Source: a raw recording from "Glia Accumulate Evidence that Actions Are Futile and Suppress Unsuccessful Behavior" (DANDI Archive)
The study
The authors image calcium across the brain of paralysed larval zebrafish in virtual reality, to ask how the brain detects that actions are failing and switches between active and passive behaviour. Tail electrodes record fictive swim commands while a forward-drifting grating prompts swimming.

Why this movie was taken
It is one of many whole-brain recordings of neurons, glia or both. This excerpt was placed around a randomly chosen stop in swimming; it was not chosen for what it shows and may be uneventful. A 6-day-old larva (20161206-2) is seen from above by light-sheet, forebrain left, hindbrain right. GCaMP6f reports calcium in radial astrocytes (glia). Left panel: fluorescence. Right panel: dF/F against each pixel's 20th percentile in the clip, black 0 to white +48%, smoothed, dim pixels damped. Mean of 4 mid-depth planes, so depth is lost; pixels binned 5x5; no motion or bleaching correction. 150 frames, 0 to 57.38 s, about 0.39 s apart; spatial scale not recorded. Open loop (no visual feedback from swims) throughout; grating drifts forward, at 2x speed 29.5 to 29.9 s. Fictive bouts: one at 1.0 s, eight 9.7 to 25.6 s, five 43.2 to 51.9 s; strongest at 24.4 and 48.1 s.

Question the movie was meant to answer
Does radial astrocyte calcium change during futile swimming and pauses in it, and if so where and when?

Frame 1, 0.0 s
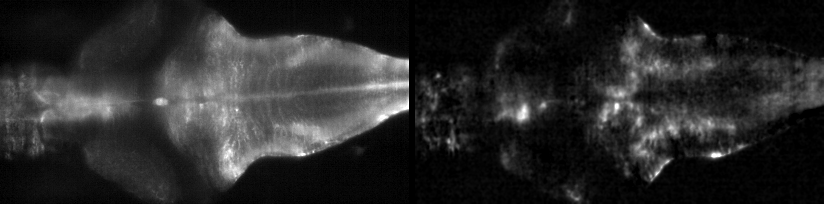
The cells reporting here are radial astrocytes, glia whose somata sit along the ventricle near the midline and whose long processes run through the neuropil to the brain surface. Their GCaMP6f outlines the hindbrain best, with a bright midline seam and fine arcs of process crossing each side, while the midbrain and forebrain are dimmer.

Normally a forward-drifting grating makes the larva swim, and the resulting visual slip tells it the swim worked. In open loop that feedback never comes, so every fictive bout fails. In other work on larval zebrafish, repeated failure excites noradrenergic hindbrain neurons. Noradrenaline, through α1 receptors, raises astrocyte calcium, and the astrocytes then recruit inhibitory neurons that suppress swimming [PMC12265949]. The recording asks whether glial calcium follows bouts and pauses this way.

One second before the first bout in the clip, glial calcium is patchy rather than globally raised. It is highest, over 20% above the clip's low level, in clusters near the midline at the front of the hindbrain and in a small forebrain-side focus. The two lateral rostral hindbrain bands and the caudal columns beside the midline are modestly raised, at about 10 to 12%, and the medial hindbrain between the bands less so, at about 7%. The patches may be spontaneous microdomain activity or the tail of an earlier event. The bright rim spots could be small movements of the brain edge.

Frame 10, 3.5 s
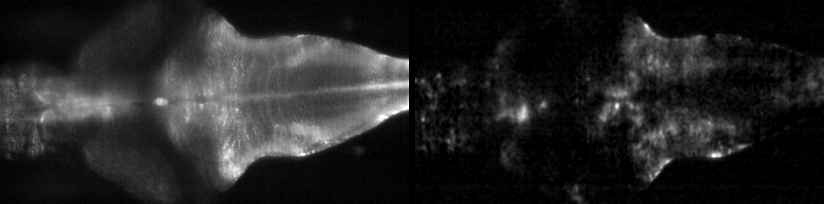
A single futile bout at 1.0 s does not set off a lasting, brain-wide astrocyte response. In the caudal hindbrain, glial signal rises slightly on both sides at 1.2 to 1.5 s, from about 7 to 12%, is falling by 2.3 s, and ends below where it began. That rise is only a little larger than the dip just before it. It also comes within a few tenths of a second of the bout, faster than I would expect from noradrenaline acting through α1 receptors and store release. A brief tissue shift as the larva tries to swim, or fast local input to the glia, is as likely.

In the tectum on one side, a thin streak lights up at about 1.5 s and is gone by 3.1 s. One flash close to a bout cannot be assigned to it: the streak could be a glial process active on its own, or a structure responding to the drifting grating. The rostral midline clusters and the forebrain-side focus persist, while the lateral hindbrain bands dim slightly. The caudal decline fits recovery from earlier activity, with one failure apparently too little to recruit the glia.

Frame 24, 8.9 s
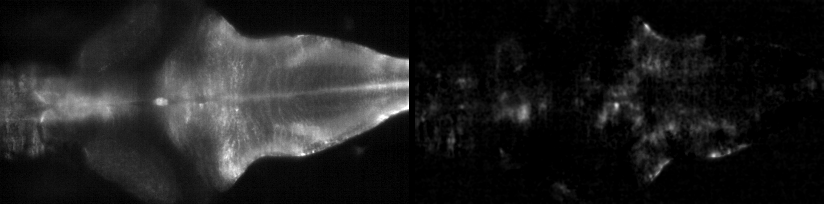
Astrocyte calcium drains slowly through this pause, with no swimming to renew it. The lateral hindbrain bands fade gradually on both sides, more completely toward the caudal end, and the forebrain-side focus and scattered forebrain signal weaken too. The rostral midline clusters dim but keep their pattern, and one small spot beside the midline stays bright, so these glia probably hold calcium up longer or receive steadier local input.

A smooth, seconds-long decline suits calcium being pumped back into stores and out of the cell after earlier activity, although uncorrected bleaching could add to it. In the tectum, the thin streak brightens again at about 5.4 to 6.2 s, roughly 4 s after its first flash, and is gone by 6.9 s. With no bout nearby, this weakens any link between the earlier flash and the bout. The process may be active spontaneously, or driven by the grating, which drifts throughout.

The hindbrain glia are therefore near their lowest level so far just before swimming resumes at 9.7 s. That would fit fading glial suppression, but does not show it.

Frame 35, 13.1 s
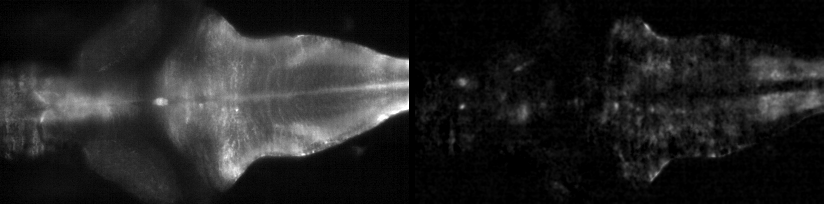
The caudal hindbrain now responds as futile swimming resumes. Shortly after the 9.7 s bout, GCaMP6f signal rises on both sides of the midline seam. It peaks at 10.4, 11.6 and 13.1 s with a partial fall after each of the first two, much more than the flicker during the pause. These pulses may follow successive bouts, making the small rise after the first bout look more like a real swim-linked signal.

Such fast pulses fit local motor-circuit input to glial processes better than slow noradrenergic recruitment. Movement remains a rival for part of the pattern: at 10.4 and 11.6 s the lateral rostral hindbrain darkens on both sides as the medial part brightens, as a small shift in depth could do.

A slower response also begins. The lateral rostral bands and the foci at their front reach their lowest level near 11.6 s, then turn upward together on both sides from about 12.3 s, less than 3 s into the series. That is early but still slow enough for neuromodulation.

The rostral midline clusters weaken by 13.1 s, while two small forebrain foci stay active. The tectal streak flashes around 9.6 to 10.0 s and again from 13.1 s. Four flashes about 4 s apart, in swimming and pause alike, suggest a steady driver such as passing grating cycles rather than the bouts.

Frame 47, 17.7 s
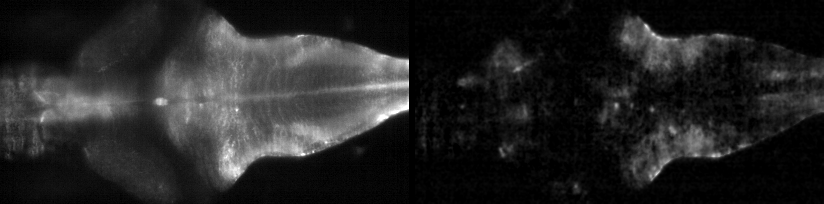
Two kinds of glial response now separate. Caudal hindbrain astrocytes keep pulsing on both sides of the midline, high at 13.1, 15.4 and 16.9 s, with each pulse largely gone within about 0.8 s. The same territory lights up each time, with little shift in its borders, which favours repeated local input over movement. Individual bout times are not given here, so a bout-by-bout match remains a guess.

Meanwhile, astrocytes in the lateral rostral hindbrain keep gaining calcium on both sides. Their signal dips briefly with caudal pulses, but each trough between pulses is brighter, and it is high at 17.7 s as the caudal signal falls. The foci at the front of the bands climb more smoothly over the same seconds. This slow build-up, already under way at the start of the interval, is what noradrenergic drive accumulating over failed bouts could produce through store release, though noradrenaline is not measured. These bands also started the clip bright, so that state may have been the tail of an earlier episode like this one.

In one side of the tectum, a diffuse patch grows steadily beside the streak, while the streak itself flashes at 13.1 to 13.9 and 16.9 to 17.7 s on its roughly 4 s rhythm. The patch therefore looks like slow regional recruitment and the streak like a separate, perhaps visually driven, signal. The rise is still regional, not brain-wide.

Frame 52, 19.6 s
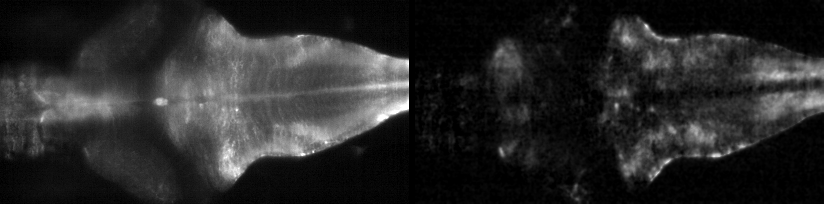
Caudal hindbrain astrocytes finish one calcium pulse and start another. Their signal drains until 18.9 s, then climbs steeply on both sides at 19.3 s and higher still at 19.6 s. The rise fills two columns flanking the midline and spreads into the neuropil beside them, while the seam, where glial somata sit, stays dark. That pattern suggests calcium entering or being released in the processes, near active motor circuits, rather than a wave spreading from the cell bodies. The brain outline barely moves, so displacement explains this poorly. A bout just before 19.3 s is a likely trigger, but its time is not given.

The lateral rostral bands stay raised throughout the caudal lull, strengthening the case for a separate, slower process that outlasts individual pulses, such as accumulating neuromodulation.

Near the front of the tectum, the thin streak fades by 18.5 s but the diffuse patch persists, so the patch does not depend on that process alone.

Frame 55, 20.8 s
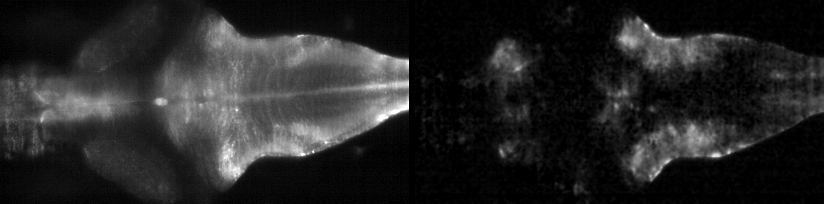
Caudal hindbrain astrocytes end this pulse quickly. The signal in both columns beside the midline drops most between 19.6 and 20.0 s, then more slowly, leaving only a faint trace and one small spot by 20.8 s. A fall this fast is close to what GCaMP6f itself allows, so the underlying calcium is probably cleared within a few hundred milliseconds, which fits brief local input better than prolonged store release. Reporter leaking into neurons could also give such fast signals.

The lateral rostral glia do the opposite: their patchy signal fills in on both sides into broad, brighter bands by 20.4 s and holds there. Further slow recruitment, perhaps neuromodulatory, could explain this. However, the medial hindbrain darkens at the same time, so part of the gain may be recovery from a small bout-linked tissue shift.

In the tectum, the thin streak returns at 20.4 s and sharpens by 20.8 s within the persisting patch. It comes close to its regular 4 s spacing although the patch around it has brightened, so its timing is set by something other than the slow regional calcium.

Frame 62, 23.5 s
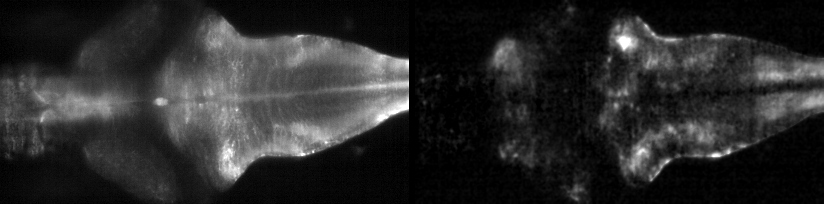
Caudal hindbrain astrocytes stay quiet for about two seconds, then begin another calcium pulse. Their signal stays low through 22.7 s, rises by 23.1 s, and jumps by 23.5 s in the same paired columns, again sparing the midline seam. This start comes before the strong 24.4 s bout, so that bout cannot have caused it; an earlier bout of the series, whose time is not given, probably did. The abrupt, straight front edge may partly reflect illumination or scanning.

The compact foci at the front of the lateral bands, already climbing on both sides, gain further during the caudal lull. One rises steeply, from about 21% at 20.8 s to 31% by 23.1 s, while its counterpart opposite goes from about 18 to 22%. The recruitment is therefore bilateral but uneven, which fits a shared slow drive with stronger local response on one side, and not a direct echo of a caudal pulse.

The neighbouring bands soften between 20.8 and 22.7 s, before the new pulse starts, so a bout-linked tissue shift does not explain that dimming. Their calcium may simply ebb when no bout renews the drive.

The tectal streak fades by 22.3 s, and its diffuse patch continues to grow.

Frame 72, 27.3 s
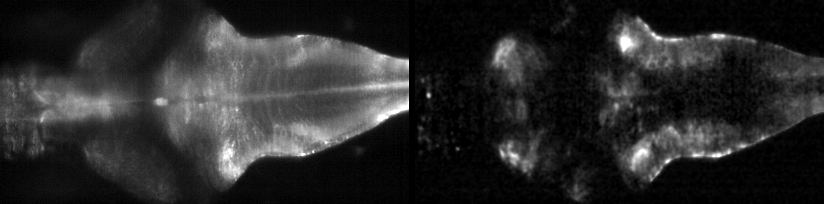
Futile swimming ends here, and the fast and slow glial signals part. Caudal hindbrain astrocytes partly drop by 24.3 s, rise again at 24.6 s just after the strong 24.4 s bout, and reach their brightest level so far at 25.0 to 25.4 s. This is the eighth separate caudal pulse since 9.7 s, the same number as the bouts recorded in the series, so one pulse per bout is the simplest reading, and the series ends at 25.6 s as the last pulse begins to fall. The biggest pulse following the strongest bout supports input scaled to motor drive, though summation with the preceding pulse could contribute. The paired columns fade by almost half by 26.2 s, but still hold about a third of the peak at 27.3 s, so a slower component follows the fast one.

The slower signals outlast swimming. The compact lateral rostral foci and the bands on both sides stay raised, and the tectal patch strengthens while the faint one on the opposite side grows steeply from about 25.4 s. Persistent calcium as swimming stops is what glial suppression would predict, but the timing alone cannot show cause. The medial hindbrain darkens meanwhile, so this is still not a brain-wide rise.

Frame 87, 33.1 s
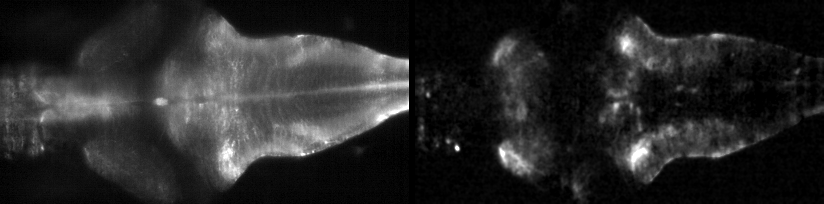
Astrocytes in the lateral rostral hindbrain hold their calcium for several seconds after swimming stops, then slowly let it go. The bands on both sides are highest at about 29.3 s, nearly 4 s after the last bout, and have lost some 40% by 33.1 s. The caudal columns drain smoothly too, from about 11% at the start to 2% by 33.1 s, so their fast pulses leave a slow tail. The medial hindbrain stays dark as the bands fade, so a reciprocal tissue shift explains this slow signal poorly. Lingering neuromodulation or slow store release and reuptake are likelier, and the overlap with the early pause remains compatible with glial suppression of swimming.

The compact rostral focus on one side shrinks, while its counterpart opposite stays bright. Near the midline, a few small medial spots emerge from 28.5 s and persist, and a thin hindbrain process sharpens by the end, probably local activity in individual glia.

The tectal patches are already strong by 29.3 s, before the brief grating speed-up, and no clear jump follows it. The side that recruited later overtakes the other by 29.3 s and peaks near 30.4 s, while the first side fades, so local state matters more here than that stimulus.

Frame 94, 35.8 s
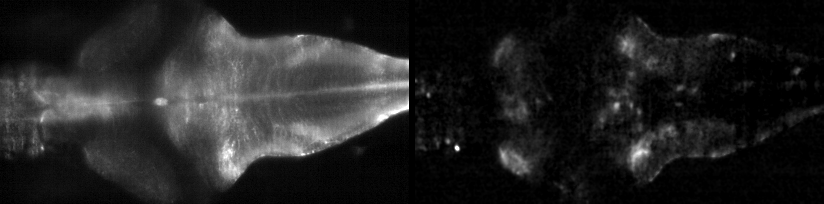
Astrocyte calcium keeps draining through the pause. The lateral rostral bands dim smoothly on both sides, the compact foci at their front shrink and weaken, and the tectal patches fade together, one still clearly stronger than the other. A parallel decline over seconds, in regions that rose at different times, fits waning neuromodulatory drive plus calcium reuptake and extrusion. Bleaching alone is unlikely, because three small medial spots do not dim while the bands around them lose almost half of their remaining signal.

Those spots hold their positions, so individual glia or their processes probably sustain calcium locally. The thin process near the midline weakens by 35.8 s. Far back on one side, one small spot is already lit and flares again near 35.0 s, and a second grows from 33.1 s. With no bout near them, they look like spontaneous local events; the caudal columns show no pulse.

Swimming does not resume until 43.2 s, yet most of the band signal is already gone. If glia helped start this pause, raised calcium at this level may not be needed throughout it; downstream effects could last longer.

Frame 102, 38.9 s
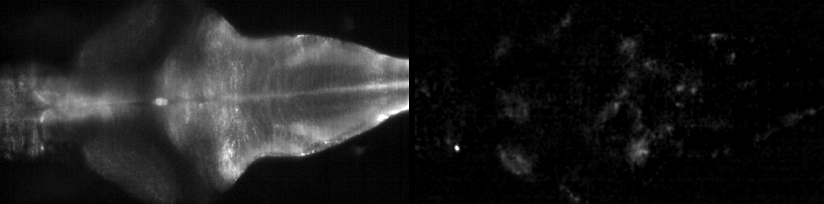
The hindbrain astrocytes finish clearing their calcium while the larva remains passive. The lateral rostral bands lose most of what is left between 36.2 and 37.4 s and are nearly at baseline by 37.7 s, about 12 s after the last bout. The compact foci at their front and the stronger tectal patch fade more slowly and are still faintly raised at 38.9 s. This uneven decay suggests that local release or reuptake differs between glial territories, even if a shared neuromodulatory drive is waning. Baseline here is only the clip's own low level, so true rest is unknown.

The small medial hindbrain spots change little, supporting locally sustained calcium, whereas the rostral midline focus finally weakens. Of the two far-caudal spots, one is gone by 38.5 s and the other still holds over half its peak, and neither spreads, as brief local events in separate cells or processes would behave. The caudal columns stay silent.

The bands are thus near their floor more than 4 s before swimming resumes at 43.2 s, much as before the 9.7 s bout. Fading glial suppression could permit the restart, but the clearance does not trigger it immediately.

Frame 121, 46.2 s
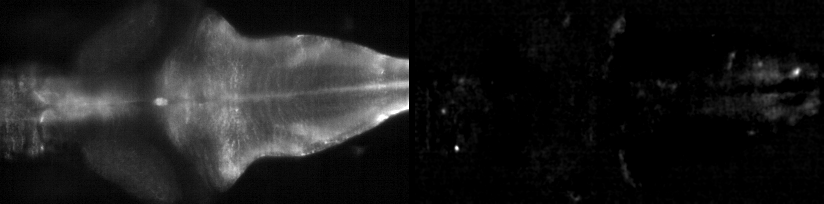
The caudal hindbrain astrocytes respond again as futile swimming resumes, while the slow glial system remains at rest. The tectal patches and last rostral foci fade almost completely by 42.4 s, and no caudal pulse precedes the 43.2 s bout. By 43.5 s both columns beside the midline are lit; they are nearly dark at 45.1 s, then brighter at 46.2 s, again sparing the seam. Silence through the pause and return with swimming strengthen the link to motor activity, though leaked neuronal reporter remains possible. Faint paired arcs at the rostral hindbrain edges come and go with the pulses, so some tissue shift probably accompanies each bout.

Within one column, a compact spot appears by 45.1 s between pulses and persists, probably local calcium in one cell or process. The lateral rostral bands are still flat 3 s into the new series; in the first series they had turned upward less than 3 s after swimming resumed. The slow system starts later here, after only two weak pulses, so accumulated or stronger drive may be needed to recruit it.

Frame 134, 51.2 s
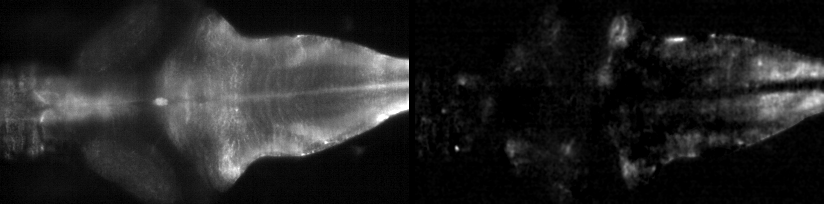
The futile bouts now recruit both glial systems again. The caudal hindbrain astrocytes pulse at 47.4 s, fall to a trough at 48.1 s, then rise steeply right after the strong 48.1 s bout to a much higher peak at 49.3 to 49.7 s. They drop sharply by 50.4 s and rebound by 51.2 s, probably with the last bout of the series. The paired columns again spare the seam. The larger pulse after the stronger bout fits input scaled to motor drive. The compact spot in one column weakens during the 50.4 s trough, so it is not independent of the pulses.

The slow system follows. The lateral bands first show on both sides in the 48.1 s trough, about 5 s into the series and too early to be a response to the strong bout. They are hidden during the next caudal pulse, are clear by 50.4 s, and partly dim at 51.2 s as medial hindbrain brightens. Some bout-linked tissue shift is therefore mixed in, but the level seen between pulses climbs, as drive accumulating over failures, such as noradrenaline, could make it. The foci at the rostral hindbrain edges strengthen from 48.5 s.

The tectum flashes its streak at 47.8 to 48.5 s on the usual rhythm, then gains patches on both sides, clearer on one. Glia are therefore rising across several regions before swimming stops.

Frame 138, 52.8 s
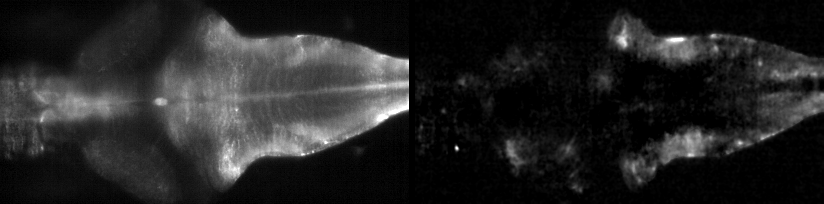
The futile series ends, and the hindbrain glia repeat the pattern seen at the first stop: the fast caudal calcium collapses while the lateral rostral bands stay up. The caudal hindbrain astrocytes peak at 51.6 to 52.0 s, as the last bout ends at 51.9 s, then fall at 52.4 s to about half of the peak by 52.8 s. This is the fifth caudal pulse since 43.2 s, equal to the five recorded bouts, just as eight pulses matched eight bouts in the first series. Coupling close to one pulse per bout fits, though without each bout's time it remains an inference. Pulse size differs widely, so bout strength or accumulated calcium probably matters too.

The lateral rostral bands brighten together on both sides at 52.4 s and further at 52.8 s, as the medial hindbrain darkens. A step this quick is faster than noradrenergic build-up should be, so recovery from a bout-linked tissue shift probably unmasks some calcium already gained. Whether the bands outlast swimming will show how much is real.

In the tectum, the thin process flashes at 51.6 to 52.0 s and fades, while the opposite patch persists.

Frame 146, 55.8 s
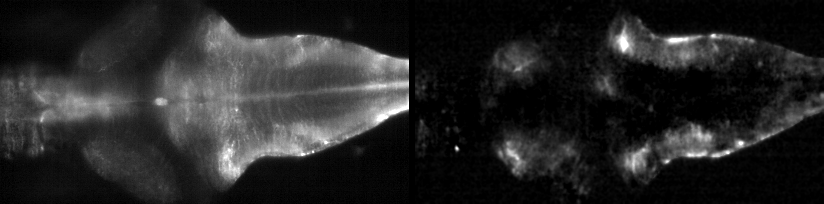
The slow glial calcium outlasts swimming again, which answers the question left open at 52.8 s: much of the lateral rostral signal is real. The bands on both sides brighten by about 40% until 54.3 to 54.7 s, then begin to soften by 55.8 s, nearly 4 s after the last bout. The medial hindbrain, already dark by 53.1 s, barely changes, so recovery from a bout-linked shift cannot sustain them. Lingering neuromodulatory drive with slow store release and reuptake fits better. The caudal astrocytes show no new pulse and drain slowly, from about 15% at 52.8 s to 7% at 55.8 s, the same slow tail as after the first stop.

Recruitment grows after swimming stops. The compact foci at the front of the bands strengthen markedly on both sides, and the tectal patches grow on both sides, with the thin process flashing within the weaker one at 55.5 to 55.8 s on its regular rhythm. A small medial hindbrain spot becomes clear by 53.9 s and persists, as similar spots did in the previous pause. Repeating this sequence fits glial suppression of swimming, but remains correlation.

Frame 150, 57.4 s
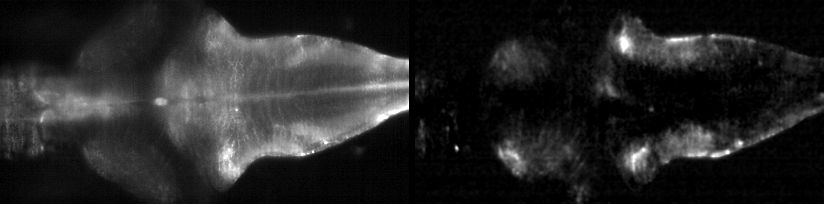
The astrocytes stay in the post-swim state to the end of the clip, 5.5 s after the last bout, with some territories clearing while others still gain calcium. The caudal columns and the faint diffuse calcium in the caudal lateral hindbrain wane by 57.4 s, and the lateral rostral bands soften only a little. Of the compact foci at their front, one holds its level and the other is still climbing. The caudal end also faded most completely in the first pause, so these glia may receive less neuromodulatory drive or clear calcium faster.

Both tectal patches continue to brighten, so slow recruitment there has not peaked. In the weaker patch the thin process fades by about 57.0 s while its diffuse surroundings gain, again separating the brief rhythmic flashes from slower regional calcium. The small medial hindbrain spot persists.

Across both series, caudal calcium pulses during swimming, whereas lateral rostral and tectal calcium builds over several bouts and outlasts them. That order fits accumulating futility signals and glial suppression, but two stops without perturbation cannot establish cause, and the clip ends before this episode clears.

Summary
Radial astrocytes can integrate repeated failure. In other work, futile swimming drives noradrenergic neurons, noradrenaline raises glial calcium, and the glia recruit inhibition that halts swimming [PMC12265949]. Here GCaMP6f shows two responses. After the single bout at 1.0 s, caudal hindbrain calcium rose briefly and older lateral signal drained. During the 9.7 to 25.6 s series, paired caudal columns beside the midline gave eight pulses for eight bouts, the largest at 25.4 s after the strongest bout. Lateral rostral bands and the foci at their front rose from about 12.3 s and a tectal patch grew, joined by its opposite mainly from 25.4 s. When swimming stopped, caudal calcium fell to a third of its peak by 27.3 s and drained more slowly after that. The bands peaked near 29.3 s and cleared by 37.7 s. Five caudal pulses came with the five bouts of 43.2 to 51.9 s. The bands first showed at 48.1 s, brightened further after the last bout, and remained raised with the tectal patches at 57.4 s. Bout-linked tissue shifts probably dim the bands during each pulse, but cannot explain their persistence.

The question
Yes: radial astrocyte calcium changes regionally. Caudal hindbrain signal pulses during futile swimming, drops by half or more within about two seconds of its end, then fades over several seconds (46.2 s lit; 27.3 s a third of peak; 57.4 s nearly gone). Lateral rostral hindbrain calcium turns up about 3 s into the first series and 5 s into the second, while the tectum lags or varies by side (17.7 s). Both outlast swimming (27.3, 57.4 s), and the bands clear about 12 s after the last bout in the one complete later pause. At 46.2 s, 3 s into the second series, the slow regions are still dark. Two other glia-labelled larvae in open loop also show rostral hindbrain signal that builds across a series and outlasts it.

The movie answers where and when fairly clearly, but only partly overall: there are two series, uncorrected depth motion and bleaching, averaged depth, and no closed-loop glial comparison. It cannot show that failure drives the rise or that glia stop swimming.

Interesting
Caudal pulses match the bouts in number and spare the midline seam. Glial processes may sense local motor activity, or reporter may leak into neurons: in a neuron-labelled larva of the same dataset, swim-linked signal fills similar paired caudal columns, with similar dips at the lateral rostral edge. I am fairly confident of the pattern, unsure of the cell type. Imaging glia and neurons in separate channels, with every bout timed, would test this.

The thin tectal streak flashes every 3.9 s throughout, in swimming and pause. Its rhythm shifts by about 0.4 s after the grating speed-up, matching the extra travel, and other larvae show the same rhythm at the lateral midbrain edges. It is probably locked to the grating, as a visual response or stray stimulus light, rather than spontaneous firing of one process. Changing grating speed or stopping it would test this.

The slow signal is uneven between sides. Compact foci at the front of the bands recur in the same places at 27.3 and 57.4 s, and in the tectum one side leads at 17.7 s but the other overtakes by 29.3 s and leads again at 57.4 s. Dense noradrenergic input, stronger store release or refractory glia could explain this. Recurrence is fairly certain, mechanism speculative. Many repeats, mapped noradrenergic axons and α1 block would separate these.

